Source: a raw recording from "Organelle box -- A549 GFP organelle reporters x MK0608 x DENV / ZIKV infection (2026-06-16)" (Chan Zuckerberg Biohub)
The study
Live human A549 lung adenocarcinoma cells carry one GFP organelle marker and one mCherry virus reporter. Wells are uninfected or infected with the matching virus, and get MK-0608, an inhibitor of viral genome replication, or its solvent DMSO.

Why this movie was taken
It is one field of many in a drug-by-infection collection, not chosen for its content. This is well D6: Zika virus plus 30 µM MK-0608. Comparison wells are uninfected with DMSO (A6) or drug (B6), and Zika with DMSO (C6). Top left: GFP-G3BP1, a stress granule marker. Top right: label-free phase, one plane. Bottom left: mCherry pAL17, a Zika translocation sensor; from general knowledge, such sensors are anchored in the endoplasmic reticulum and move to the nucleus when cut by the viral protease. Bottom right: merge, GFP green, mCherry magenta. Four frames at 0, 6, 12 and 18 h after the first; filming began a few hours after virus was added, dose not given. Spinning-disk confocal, 0.353 µm per pixel. GFP is a maximum projection that may miss part of the cell depth; gamma 0.7, brightest parts can saturate; no bleaching, drift or focus correction. Cells can move, divide or detach unseen between frames.

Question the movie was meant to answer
In Zika-exposed cells given MK-0608, do the distributions of G3BP1 and the sensor change over 18 h, and in which cells?

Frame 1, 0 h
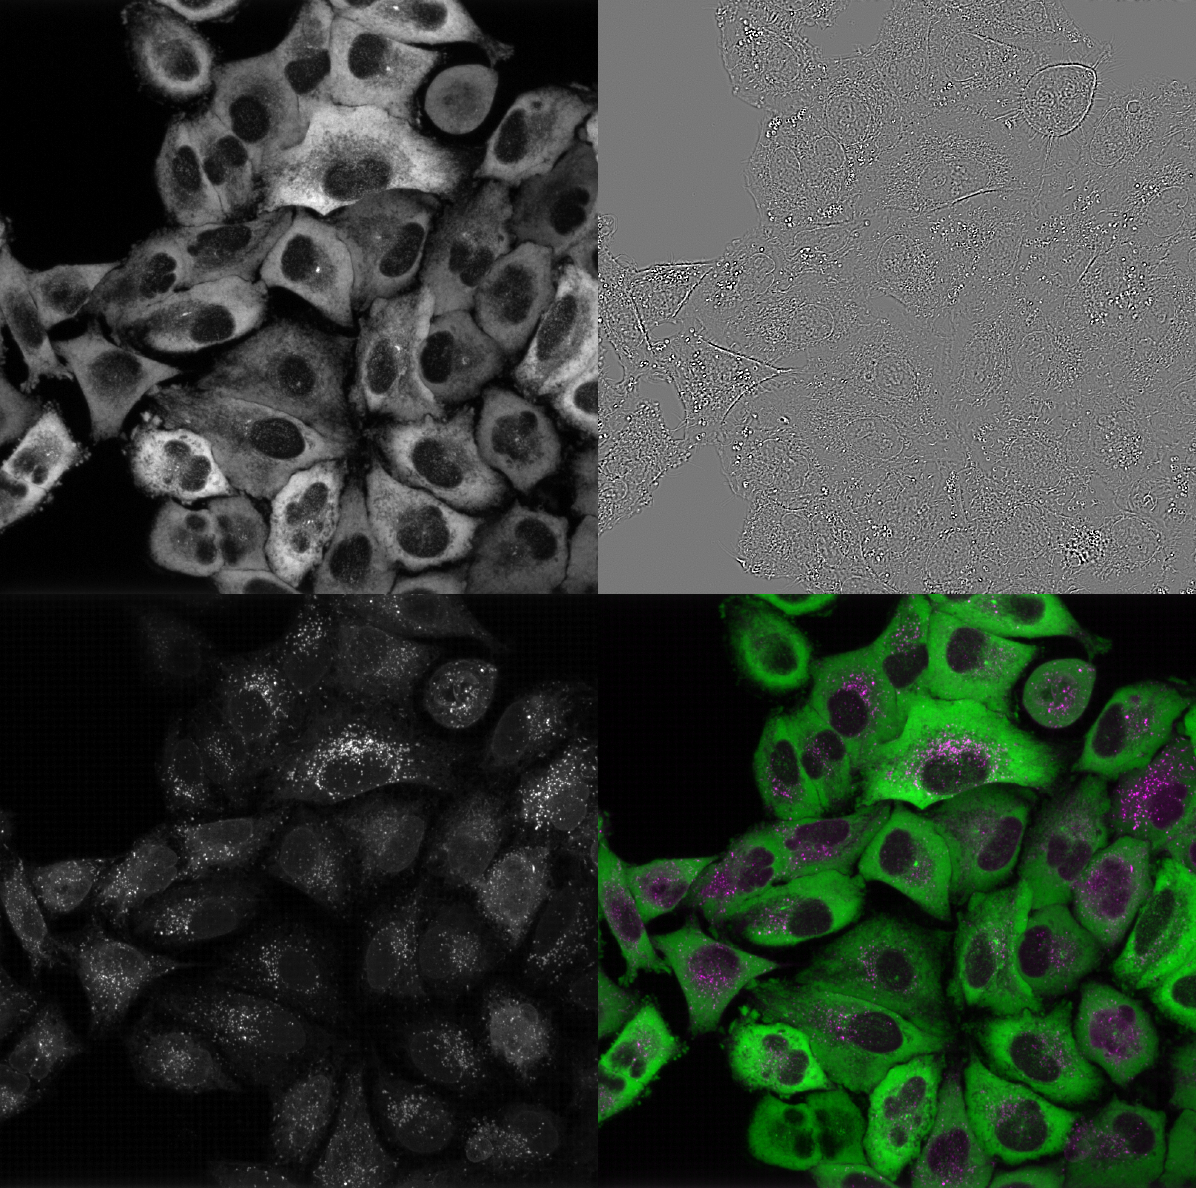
These A549 lung carcinoma cells pair GFP-G3BP1, an RNA-binding protein that reports stress granules, with an mCherry sensor of Zika protease. From other work, G3BP1 is spread through the cytoplasm until translation stalls, when it condenses with untranslated mRNA; flaviviruses often suppress this. Zika translates its incoming genome at the endoplasmic reticulum, and its NS2B-NS3 protease would release the sensor to enter the nucleus. MK-0608, a nucleoside analogue, should block genome copying, so protease should stay scarce and the sensor uncut.

At this point the cells look unstressed: G3BP1 fills the cytoplasm smoothly and is largely kept out of nuclei, with only isolated bright specks beside a few nuclei, as in uninfected cells and too few to call a stress granule response. Its level varies between cells, probably through differing expression. The sensor looks uncut: beneath bright perinuclear puncta, it faintly traces nuclear rims and a lacy cytoplasmic network in many cells, as an endoplasmic reticulum anchor would. The puncta may be lysosomes holding acid-resistant mCherry; they occur without virus too. A few nuclei carry a weak diffuse signal, probably from sensor above and below the nucleus, so it does not identify infected cells. One rounded cell, tethered by retraction fibres and with G3BP1 spread throughout, is probably in mitosis.

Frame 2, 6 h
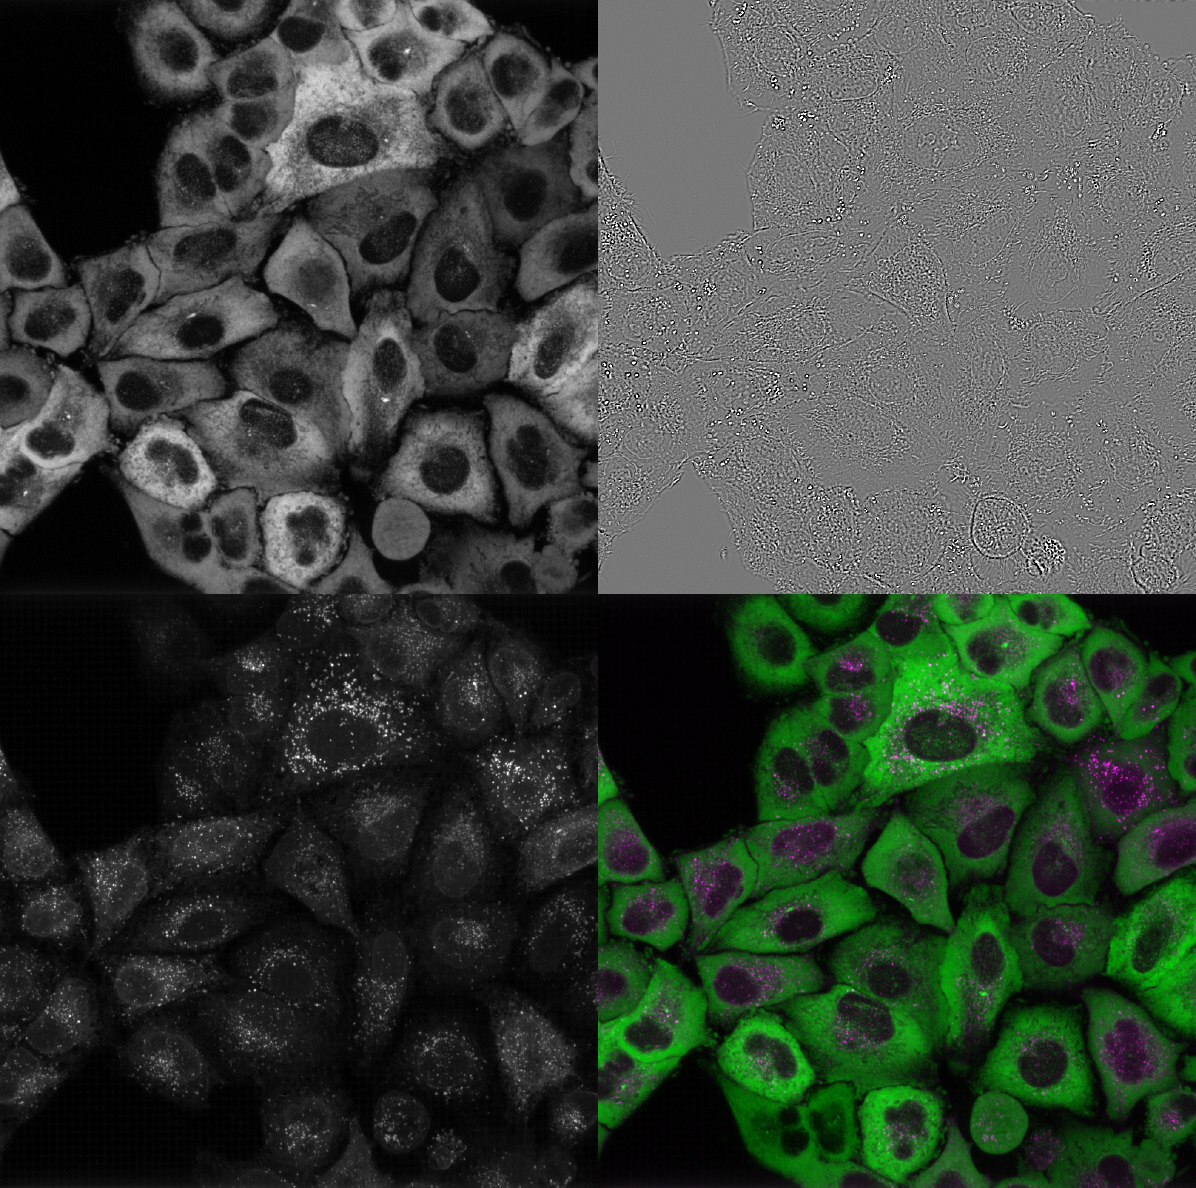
The cells keep growing and translating as if unstressed, with no sign yet of a stress granule response or protease activity. G3BP1 stays smooth in the cytoplasm, with the same sparse specks beside a few nuclei. The sensor remains in puncta, nuclear rims and network, and no nucleus has clearly filled with it. This does not yet show the drug working: in a field of the Zika well without drug, nuclei are also almost all unfilled at this time, so too little protease has built up to tell. In Vero cells, Zika RNA production began only 10 to 12 h after infection [PMC4862633].

The population is cycling. Smaller cells now occupy the place of the earlier rounded cell, which probably divided. A neighbour of the large G3BP1-rich cell seems to have become two small cells with clustered puncta. Another cell has rounded up, probably for mitosis, beside a blebbed body, perhaps a dying cell, that was already there at the start.

In the large cell, sensor puncta have spread from a perinuclear cap through the cytoplasm, and more can be resolved (about 180 to 260), while its nuclear signal has not risen: probably vesicle transport and some accumulation, perhaps in lysosomes, rather than cleavage.

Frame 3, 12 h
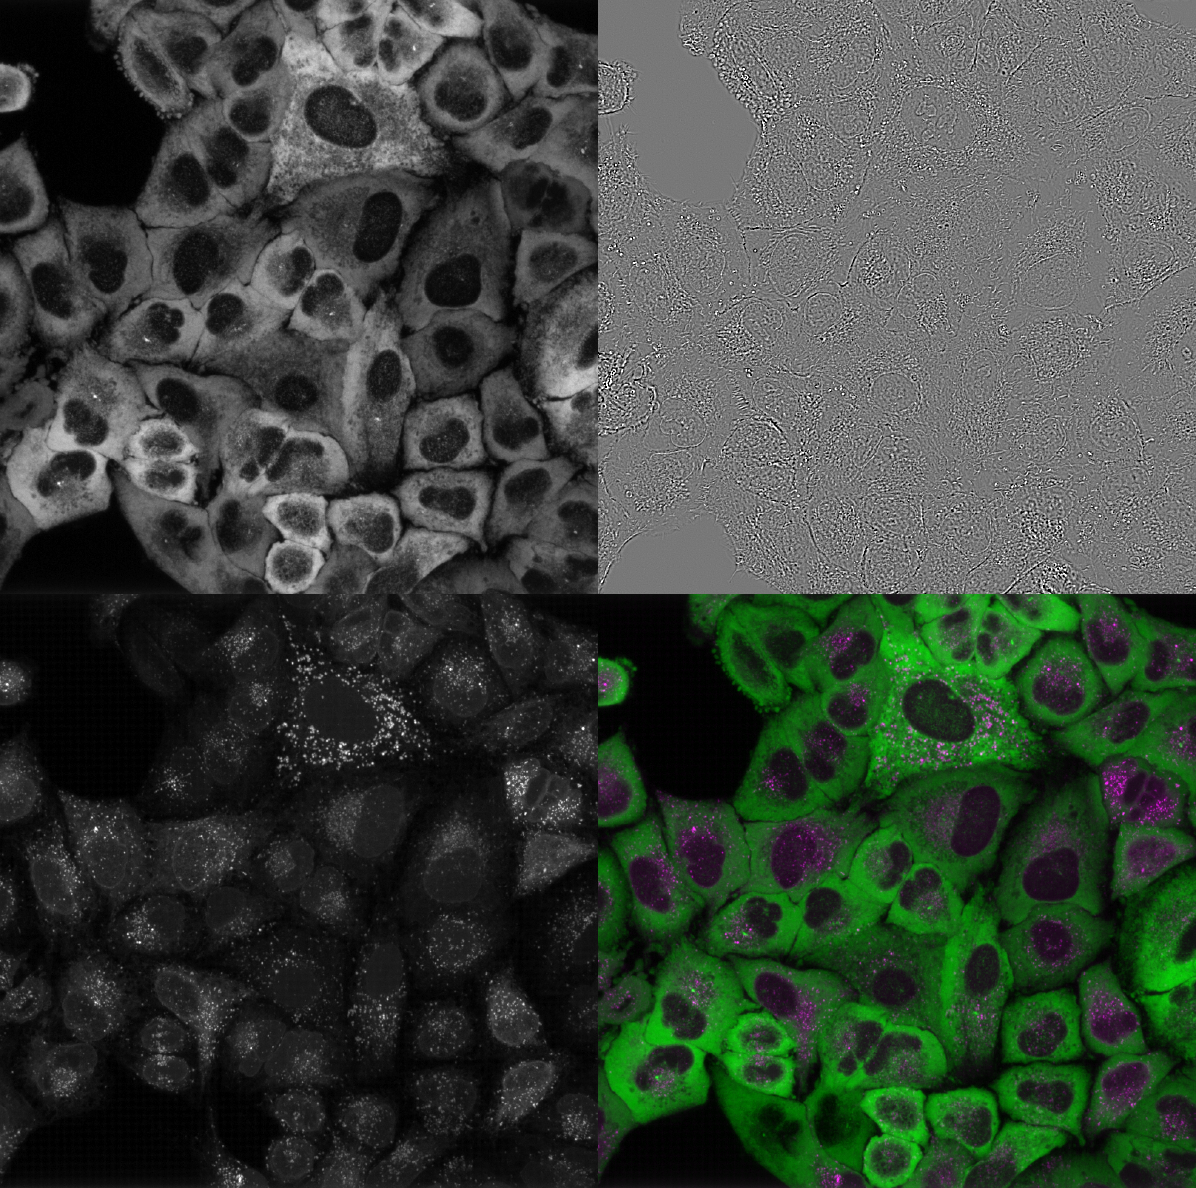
MK-0608 is probably holding the infection back while the cells go on proliferating. G3BP1 remains smooth, with the same sparse perinuclear specks, which argues against widespread translational arrest. The sensor still outlines many nuclei, some flattened cells show a diffuse nuclear haze, and no nucleus clearly fills. In a field of the Zika well without drug, most nuclei have filled with sensor by this time and many cells carry G3BP1 foci, so the quiet here fits a block on genome copying, although a few nuclei have filled in another field of this treated well.

Pairs of small cells, many G3BP1-bright, now occupy the places of several single cells, including the kite-shaped cell at the centre, the elongated cell beside it and the bright oval cell near the lower gap. These are probably daughters, though the divisions fell between frames.

The large cell has not divided. Its puncta are slightly coarser but no more numerous, and its nuclear signal is unchanged, so vesicles, perhaps lysosomes, probably hold slightly more sensor. A rounded, G3BP1-dim cell near the opposite margin excludes sensor from a central bar, as mitotic cells do, so it is probably dividing; the blebs beside it may come from a dying cell.

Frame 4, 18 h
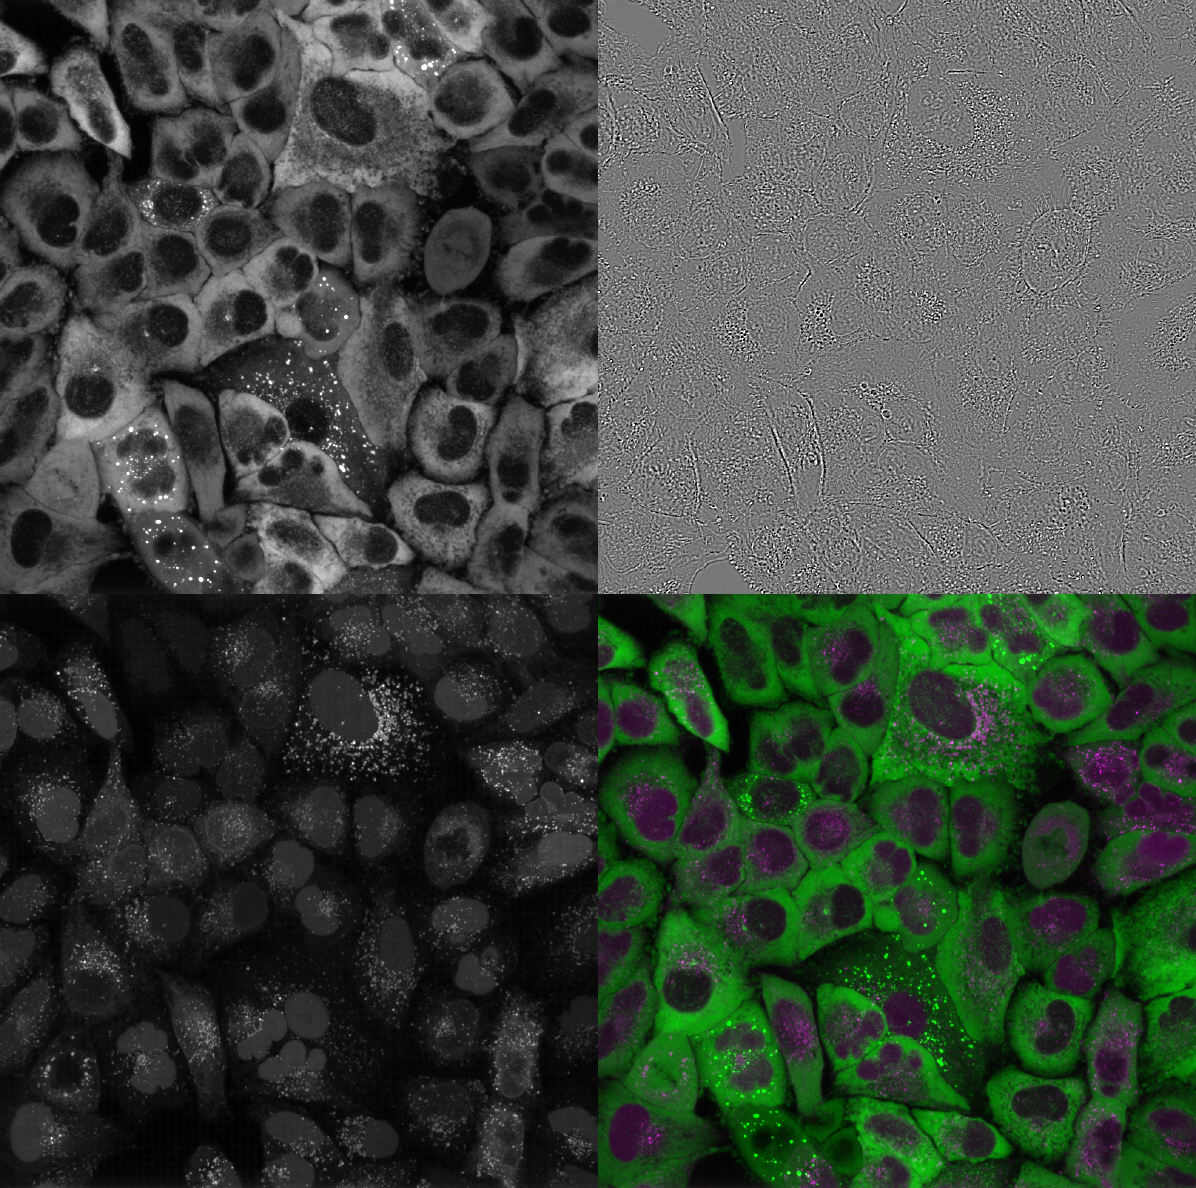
Protease activity now appears to be breaking through the drug. Sensor has filled roughly half of the nuclei evenly, and many of these have lost the bright rim and cytoplasmic network, as expected when it is cut from the endoplasmic reticulum. Nuclear signal has about doubled in the large cell and risen about 2.5-fold in the flat cell low in the centre. Uninfected cells given the same drug show no such rise by this time, so it is probably cleavage, later than the 12 h filling in a field of the Zika well without drug.

G3BP1 has condensed into bright cytoplasmic foci in about seven scattered cells. The flat cell was smooth at 12 h; its already dim cytoplasm has darkened further around many foci, as expected if G3BP1 moved into them. At least four of these cells have clearly filled nuclei, but most filled cells keep G3BP1 smooth. The foci are absent without virus, so drug or culture stress alone is an unlikely cause. Double-stranded viral RNA could trigger stress granules through PKR, or smaller G3BP1 bodies through RNase L, as in other A549 work [PMC7008361]; shape alone does not decide.

The large cell's puncta are dimmer overall, so they have stopped accumulating sensor.

Division continues: two cells with G3BP1 throughout and sensor excluded from a central zone are probably mitotic, and cells have nearly closed the large gap.

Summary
GFP-G3BP1 reports translational state: from other work, it stays diffuse while cells translate and condenses with stalled mRNA into stress granules. The sensor should enter nuclei when Zika protease cuts it, and MK-0608 should limit protease by blocking genome copying. At 0 h, G3BP1 was smooth, with isolated perinuclear specks, and the sensor marked puncta, possibly lysosomes, over faint nuclear rims and a lacy network that fit an endoplasmic reticulum anchor. At 6 and 12 h, G3BP1 remained smooth and no nucleus had clearly filled, although some showed faint haze. Without drug, a Zika field already had widespread nuclear sensor and G3BP1 foci at 12 h. By 18 h, sensor had filled roughly half of the nuclei here and about seven scattered cells had G3BP1 foci; both changes became clear between 12 and 18 h. Uninfected fields, with or without drug, showed neither change. The simplest reading is that MK-0608 delayed Zika protein build-up and did not abolish it. Rounded cells and new pairs of small cells imply continued division, while blebbed bodies suggest a few deaths. Cells nearly closed the large gap, so the population remained largely viable.

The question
Largely answered: both distributions changed, mainly in the 18 h frame. Sensor filled roughly half of the nuclei, including the large cell's, whose nuclear signal was flat to 12 h and then about doubled; puncta persisted. G3BP1 condensed into foci in about seven scattered cells, including the flat, dim cell low in the centre, which was smooth at 12 h. At least four of these had clearly filled nuclei, whereas most filled cells stayed smooth, so the sensor change is the commoner one. Another field of this well repeated both changes, with a few nuclei already filled at 12 h. Because uninfected wells lacked them, virus rather than drug is the likely cause. Limits: one or two fields per well were compared, fields of one well are not independent, the dose is unknown, and neither infection nor cleavage was measured directly. Staining for viral RNA and protein, and a blot of the sensor, are needed.

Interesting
1. Some granule-bearing cells adjoin: two lower-left cells, and the flat cell with a neighbour above. Sisters may inherit infection or stress sensitivity, or the grouping may be chance. The foci could be PKR-driven stress granules or RNase L-dependent bodies, which also contain G3BP1 in A549 cells [PMC7008361]. Low confidence; track lineages at 10-minute intervals, then stain for double-stranded RNA, phosphorylated eIF2α and poly(A) RNA, and compare PKR and RNase L knockouts.

2. The large cell never divided over 18 h, although neighbours apparently did. Its puncta multiplied to 6 h, changed little to 12 h, then dimmed overall; its cytoplasm already looked pitted in G3BP1 by 12 h. A similarly large, puncta-rich cell in an uninfected drug field had a bright nucleus from the start that did not rise, so virus is not needed for this state, and a rise in nuclear sensor is better evidence than its level. It may be polyploid or senescent, with an expanded lysosomal system. Non-division is fairly certain, the cause is not; measure DNA content, p21, senescence-associated β-galactosidase and LAMP1.

3. Many cells have lobed or multiple nuclei, already at 0 h and in apparent daughters later. Uninfected cells with or without drug show them too, so neither virus nor drug is needed; faulty mitosis or unstable nuclear envelopes in this line could explain it. The shapes are clear, the cause is a guess; film labelled chromatin and lamin in all four wells.

